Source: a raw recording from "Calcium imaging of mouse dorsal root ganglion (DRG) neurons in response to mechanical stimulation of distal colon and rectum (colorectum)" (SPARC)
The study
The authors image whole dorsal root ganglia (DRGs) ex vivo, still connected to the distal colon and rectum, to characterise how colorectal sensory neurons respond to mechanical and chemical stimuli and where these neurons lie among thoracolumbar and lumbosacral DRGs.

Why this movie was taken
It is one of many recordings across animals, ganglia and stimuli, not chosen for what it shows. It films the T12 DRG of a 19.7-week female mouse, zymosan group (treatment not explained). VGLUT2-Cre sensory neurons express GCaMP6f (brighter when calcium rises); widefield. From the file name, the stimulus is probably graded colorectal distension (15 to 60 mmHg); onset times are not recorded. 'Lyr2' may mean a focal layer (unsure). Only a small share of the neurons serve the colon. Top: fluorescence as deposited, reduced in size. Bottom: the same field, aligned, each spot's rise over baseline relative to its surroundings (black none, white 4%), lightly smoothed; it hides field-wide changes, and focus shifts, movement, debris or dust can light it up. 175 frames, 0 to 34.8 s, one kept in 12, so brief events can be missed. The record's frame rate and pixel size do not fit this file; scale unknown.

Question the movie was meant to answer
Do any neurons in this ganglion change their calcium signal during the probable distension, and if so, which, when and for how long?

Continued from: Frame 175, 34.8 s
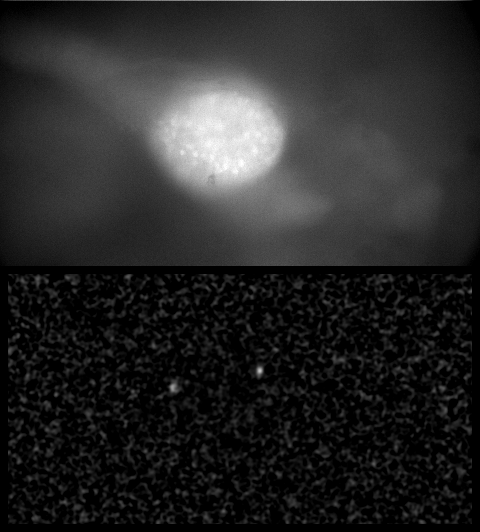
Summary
T12 sensory neurons carry signals from peripheral tissues to the spinal cord. Spikes that reach the soma open calcium channels, so GCaMP6f reports spike trains as a rise that fades once firing stops and calcium is cleared. Over this movie the ganglion stays mostly quiet, with a few neurons probably firing at staggered times.

Two different neurons near the bright margin are active first. One is raised from 1.4 to about 6 s. The other, about a third of the ganglion's length away, is active at 7.2 to 10 s and 12.4 to 15.8 s, after which a weak signal, probably a close neighbour overlapping it, lasts to about 28 s. A neuron near the opposite margin gives a transient at about 15 to 18 s. From 19 s a cell beside it rises until about 22 s, and a deeper one stays weakly raised to about 29 s. Another on this side becomes distinct at 22.8 s and stays about 2 to 3% up to the end. A neuron near one nerve bundle rises from 26.2 s and also remains up. A further weak patch near the opposite margin shows at 30 to 32 s. Signals at the ganglion's edge are probably movement.

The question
The movie answers this partly. Yes, a few neurons probably change their calcium. The sustained neuron is the strongest case: absent at 22.2 s, distinct at 22.8 s and still present at 34.8 s, about 12 s in all. It rose before the small tissue shift at 23.2 s. The neuron near the nerve bundle comes next, a trace at 26.2 s and clear by 27.6 s, lasting over 8 s. The earlier cells are weaker, 1 to 2%, but rise and fall in place.

Neither long episode shows its fall here, so their true duration is unknown and a lasting focus change is not excluded. Nor can distension be named as the cause. Pressure times are missing, and the nerve-bundle neuron is also raised for part of another recording of this ganglion made during mucosal shear and of a second probable distension recording. The sustained neuron does not clearly respond in that second distension recording, and is slightly raised, then falling, at the start of the shear one. This suits ongoing activity at least as well as a distension response.

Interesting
1. The active neurons differ in pattern: some give brief episodes, while two hold strong plateaus for 8 s or more, one of them dipping about every 2 s. In this laboratory's published protocol for lumbosacral ganglia each pressure step lasts 5 s (PMC6513768); if the same steps were used here, a 12 s plateau would have to span more than one. I am moderately sure of the difference, unsure of the cause. Retrograde tracing from the colon, with logged pressure steps and a longer recording, would test it.

2. Most active cells start separately, but some lie close together: two neighbours near one margin are active in turn, and one of them rises within about half a second of the deeper neuron at 19 s. In colitis, dye coupling between DRG neurons through gap junctions rises from 0.7% to 12.1% of neurons (PMC4602093), so coupling is possible. With so few weak signals, chance or a small focus change is as likely. Comparing zymosan and control ganglia, with and without a gap-junction blocker, would test it.

3. The ganglion makes several very small shifts, including at about 10, 12, 23.2, 24.7 and 29.4 s, and the edge signal at 10 to 12 s matches one of them. Colon movement may pull the ganglion through its nerves, making the shift a rough mechanical clock. This is a guess: the two long episodes begin between shifts, not with them. Filming the colon while measuring displacement and pressure would test it.

